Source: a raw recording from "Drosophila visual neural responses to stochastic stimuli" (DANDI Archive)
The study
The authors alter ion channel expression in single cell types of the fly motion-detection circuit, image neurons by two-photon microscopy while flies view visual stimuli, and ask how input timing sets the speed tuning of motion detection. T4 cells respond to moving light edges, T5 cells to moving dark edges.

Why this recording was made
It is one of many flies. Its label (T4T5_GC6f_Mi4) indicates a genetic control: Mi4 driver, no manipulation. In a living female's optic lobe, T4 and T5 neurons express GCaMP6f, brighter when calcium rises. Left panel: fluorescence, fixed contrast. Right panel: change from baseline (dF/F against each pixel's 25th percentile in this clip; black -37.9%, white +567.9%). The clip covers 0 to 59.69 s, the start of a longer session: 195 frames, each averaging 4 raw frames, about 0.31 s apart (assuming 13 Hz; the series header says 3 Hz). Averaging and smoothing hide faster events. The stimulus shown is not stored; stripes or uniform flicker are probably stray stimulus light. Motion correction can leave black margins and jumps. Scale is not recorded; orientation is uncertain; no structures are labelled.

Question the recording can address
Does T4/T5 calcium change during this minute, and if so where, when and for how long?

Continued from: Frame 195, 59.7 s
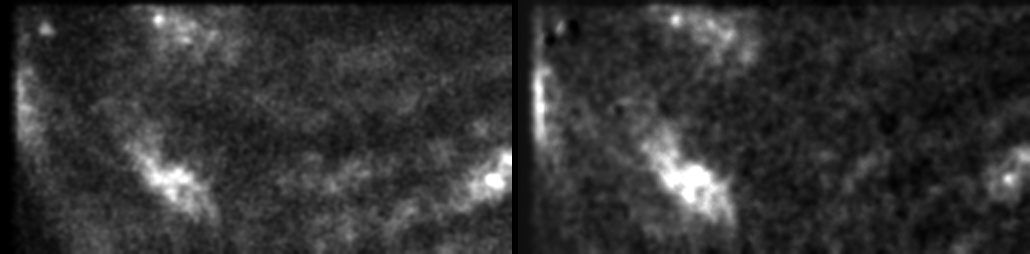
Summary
T4 and T5 neurons compute motion direction from inputs arriving with different timing. In other work, T4 dendrites lie in the medulla and answer light edges, T5 dendrites lie in the lobula and answer dark edges, and both send retinotopic axons to four lobula plate layers, one per direction (PMC5582866). Depolarisation admits calcium, which GCaMP6f reports.

Here, the population alternated between near-resting calcium and bouts of local, travelling activity. Bouts ran from about 8.3 to 14.5 s, 21.8 to 28 s, 32.0 to 38.2 s and 45.8 to 50 s, with a fifth from about 56.6 s still under way at the end. Each coincided with a slow change in field-wide background, probably stray screen light: rising in bouts 1, 3 and 5, falling in 2 and 4. Calcium recovered while the light then stayed steady. The main wave ran from the curved strip toward the field edge in bouts 1 and 2 and the opposite way in 3 and 4, and bout 5 replayed bout 1 after 48.6 s. The circuit, with unmanipulated Mi4, probably followed light and dark edges moving in one direction and then the reverse, each cell depolarising briefly in turn.

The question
Yes, T4/T5 calcium changes, and the movie answers where, when and for how long clearly at the level of neurite groups. Near-rest frames (0.0, 20.6, 43.1 and 55.4 s) contrast with strong local rises in the lower bands (12.9, 33.5 and 46.5 s), upper groups (12.9 and 46.5 s), curved strip (11.1 and 59.7 s) and outer band (11.4 and 35.7 s). Sites often stay raised for about one second, some for longer, and completed bouts last about four to six seconds. Background light lifts dF/F everywhere, and tissue shift and focal drift make thin stripes, edge spots and weak changes unreliable. The background strongly supports visual drive, but the stimulus itself is not stored. The movie does not label cells or layers, give absolute direction or speed tuning, or test Mi4's role.

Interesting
1. The outer band responds strongly each time the screen light rises and is nearly silent each time it falls, while the strip and lower bands respond to both. It may be the medulla layer of T4 dendrites, beside lobula plate layers shared by T4 and T5 terminals. Two other control flies also show bands with this preference for rising light. The pattern is secure, the anatomy is not. Labelling T4 alone would test it.

2. Neighbouring bands prefer opposite sweeps. The inner stretch of the band above the lowest responds about four times more, or better, in bouts 3 and 4 than in 1 and 2, whether light rises or falls; the lowest band leans the other way, less cleanly. They may be lobula plate layers with opposite preferred directions. Moving edges in known directions, with layers identified, would test it.

3. A compact upper cluster jumps at 23.1 s, halves from its peak within about 0.3 s, then holds a plateau to 25.2 s and fades over one to two seconds. The fast first drop argues against slow calcium clearance and for prolonged or repeated drive. Confidence is moderate, since focus may contribute. Brief flashes with a voltage indicator in the same cells would distinguish them.

